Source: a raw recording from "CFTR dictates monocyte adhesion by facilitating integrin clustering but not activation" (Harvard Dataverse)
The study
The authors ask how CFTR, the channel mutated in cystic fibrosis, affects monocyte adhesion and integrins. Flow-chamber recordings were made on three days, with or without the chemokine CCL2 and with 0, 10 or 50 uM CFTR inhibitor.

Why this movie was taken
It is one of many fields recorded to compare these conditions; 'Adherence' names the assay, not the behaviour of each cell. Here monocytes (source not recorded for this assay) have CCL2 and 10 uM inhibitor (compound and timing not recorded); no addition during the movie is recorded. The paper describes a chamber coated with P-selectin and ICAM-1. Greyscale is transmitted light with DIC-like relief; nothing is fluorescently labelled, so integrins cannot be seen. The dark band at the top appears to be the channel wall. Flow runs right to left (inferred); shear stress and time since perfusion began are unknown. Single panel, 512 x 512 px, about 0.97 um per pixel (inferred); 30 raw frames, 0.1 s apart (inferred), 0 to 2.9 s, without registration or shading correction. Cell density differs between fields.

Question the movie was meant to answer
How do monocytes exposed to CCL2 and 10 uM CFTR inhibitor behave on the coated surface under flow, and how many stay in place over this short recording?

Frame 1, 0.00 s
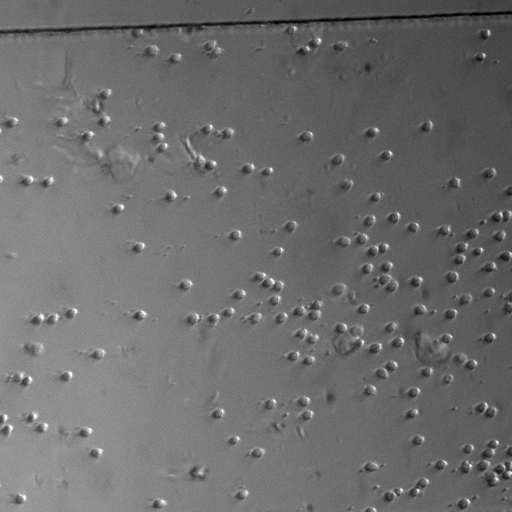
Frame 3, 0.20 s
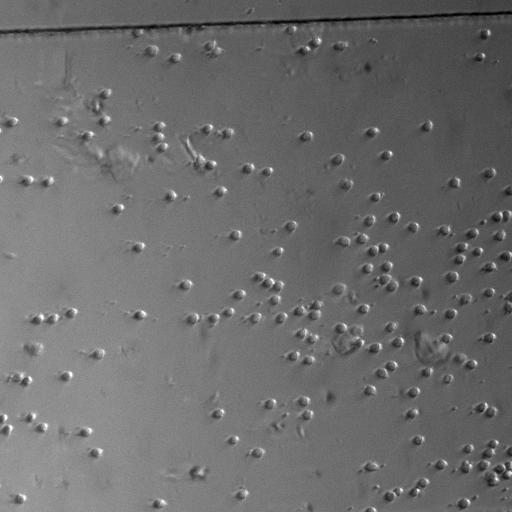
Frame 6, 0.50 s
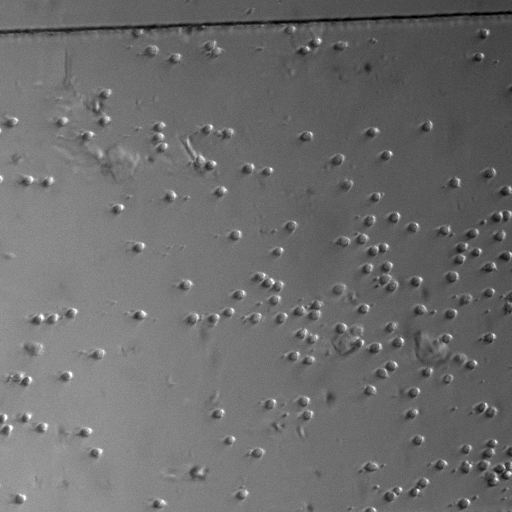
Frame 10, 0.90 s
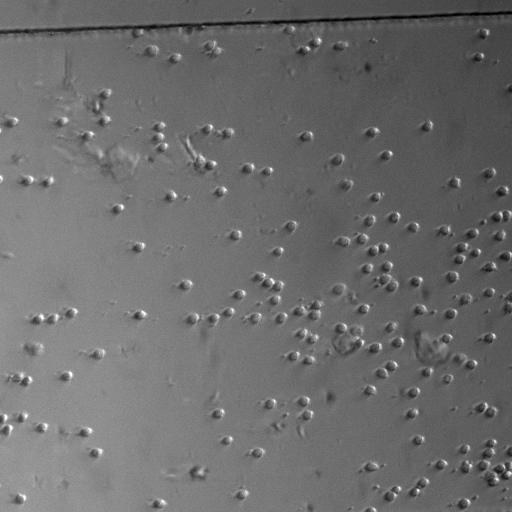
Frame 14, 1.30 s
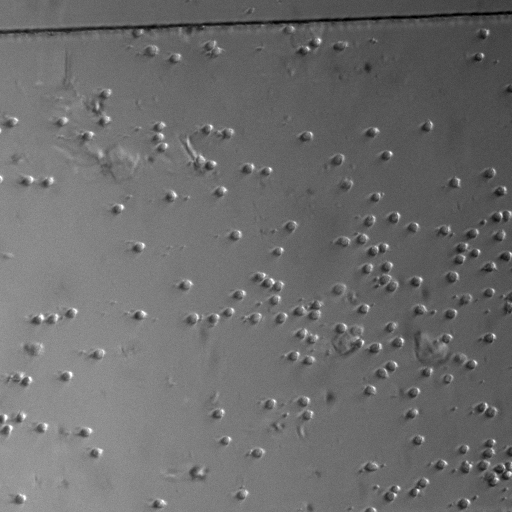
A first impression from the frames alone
No free-flowing cell or streak appears, so the arrested monocytes may barely be challenged by flow. Frames: in 30 frames I see no monocyte crossing the field, no motion streak and no new capture, although well over a hundred cells are bound. The fastest movers reach only about 17 µm/s and mostly go at 4 to 7 µm/s. Known: at shear used in many rolling assays, an unbound cell near the wall crosses tens of micrometres per frame interval of this size. Inference: either cell supply had ended and buffer was washing through, or flow was very weak. In the second case, 'nine in ten held' says little about integrin strength and the creepers could be nearly unbound. The notes leave shear unknown but do not use the missing free cells as evidence.

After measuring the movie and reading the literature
Flow over the arrested monocytes looks weak and unsteady
No loose monocyte was seen crossing the field, but a tiny drifting particle moves at only about 30 micrometres per second here, similar slow particles appear in all three sister fields, and in two of those the creeping cells tend to speed up and slow down with them, so the fluid is probably flowing weakly and unevenly and staying put for three seconds is a mild test of adhesion.

Monocytes can be called firmly adherent only if the fluid is trying to move them. The first reader saw many bound cells and none flowing past, and suspected that supply had ended or that flow was very weak.

What is missing first: shear was not measured, the source paper could not be opened, and the cause of the weak flow is untested.

No cell-sized object was seen crossing the main field. Injected in-focus cells were detected in 75 of 80 frames at 48-388 um/s, but in 0 of 36 at 776 um/s or more, and almost never when defocused. The absence therefore cannot separate the reader's two cases.

A clue the reader missed can. One faint, sub-cellular particle drifts downstream at about 32 um/s, with a score of 28 against 8.8 in a reversed-direction control. All 3 CCL2+10 uM sister fields also have slow particles, at 33-55 um/s; none was found in 2 no-CCL2 fields. Four particles in field 2 change speed together (r 0.75-0.95), which marks them as tracers of one fluctuating stream.

Creeping cells follow the particle closely in field 6 (r 0.95, best time shift 0.64) and fairly well in field 5 (r 0.69), but weakly in field 2 (r 0.37). In the main field the value runs from 0.31 to 0.87 depending on trimming, so no link is claimed there. Creepers share speed changes in main, fields 5 and 6 (r 0.35, 0.75, 0.74), not in field 2 (0.03), and only slightly in the no-CCL2 fields.

By near-wall theory, particles a micrometre or more above the surface would move at hundreds of um/s at 6 dyn/cm2. I infer a shear about tenfold lower or less. Pixel size and frame rate are inferred, and particle height is unknown, so this is a rough bound, and main rests on one particle. Background subtraction could not create a continuous moving line.

Supply had probably ended too: an earlier neutrophil study with a similar coating washed before counting (PMC5013657). 'Held for 3 s' is then a mild test of integrin strength. The idea that creepers are almost unbound is not favoured: they run at 0.12-0.18 of the particle's speed in 3 of 3 fields tested, so something brakes them.

Post-wash counting and fluctuating slow flow (PMC7231304) are known. If conditions were filmed at different flows their comparison would suffer, but that is untested. A pressure or pump log, or tracer beads, would decide.

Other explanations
1) Usual shear with a cell-free wash. For: an earlier neutrophil protocol perfused 10 min, washed 5 min and counted arrested cells in nine fields at 6 dyn/cm2; cells at 776 um/s or more would be missed, 0 of 36 frames. Against: 7 of 7 free particles tracked move at 32-55 um/s, about tenfold too slow if they are a micrometre or more above the wall. About 0.2 for main.
2) The particle in main is a fragment or platelet rolling on P-selectin and does not report flow. For: single, faint, uneven speed, and its match to creepers depends on trimming (r 0.31 to 0.87). Against: field 2's four particles move in step, and similar speeds recur in 4 of 4 fields. About 0.2 for main.
3) Irregular frame timing makes everything speed up together. Against: no duplicate frames; field 2 movers do not move in step (r 0.03); little shared change in 2 of 2 no-CCL2 fields. The file has no timestamps, so not excluded. About 0.05.
4) No flow at all. Against: no right-moving tracked cell in 6 of 6 fields. About 0.02.
5) Free cells present but defocused: not testable here (2 of 116 injected frames detected).

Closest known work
Nearest opened: PMC5013657 (passages read), neutrophils on P-selectin/ICAM-1/IL-8, arrested cells counted by field after a wash. Same: assay type and post-wash counting. Differs: neutrophils, stated 6 dyn/cm2, flow set by pressure between wells; no free-particle check in the passages read.
PMC7231304 (passages read): syringe-pump flow fluctuates, especially at low flow rate. Same: unsteady slow flow. Differs: no cells; the drive here is unknown.
PMC13685610 (passages read): follow-up on integrin clustering; no flow-chamber shear found in them.
PMC3281875 (abstract only): micro-PIV near adherent cells, the proper form of this measurement.
Left as new: only the specific observation that stray particles in these recordings show slow, uneven flow; cell-free wash and flow fluctuation are both known.

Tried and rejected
Transient detector alone missed main's faint particle, so velocity-matched stacks and kymographs were used. These stacks also score static jitter and creepers (for example rightward control 13.6 in field 6, 18.1 in field 2), so only continuous kymograph lines were accepted; candidate lines in field 5 y 60-72, field 6 y 118-136 and both no-CCL2 fields were rejected. First synthetic-cell test returned nothing, rerun smaller. First mover tracker undercounted and had jumps; replaced. Main tracer-creeper link not claimed: trimming-dependent. Field 5 particle, first missed, was added at a check.

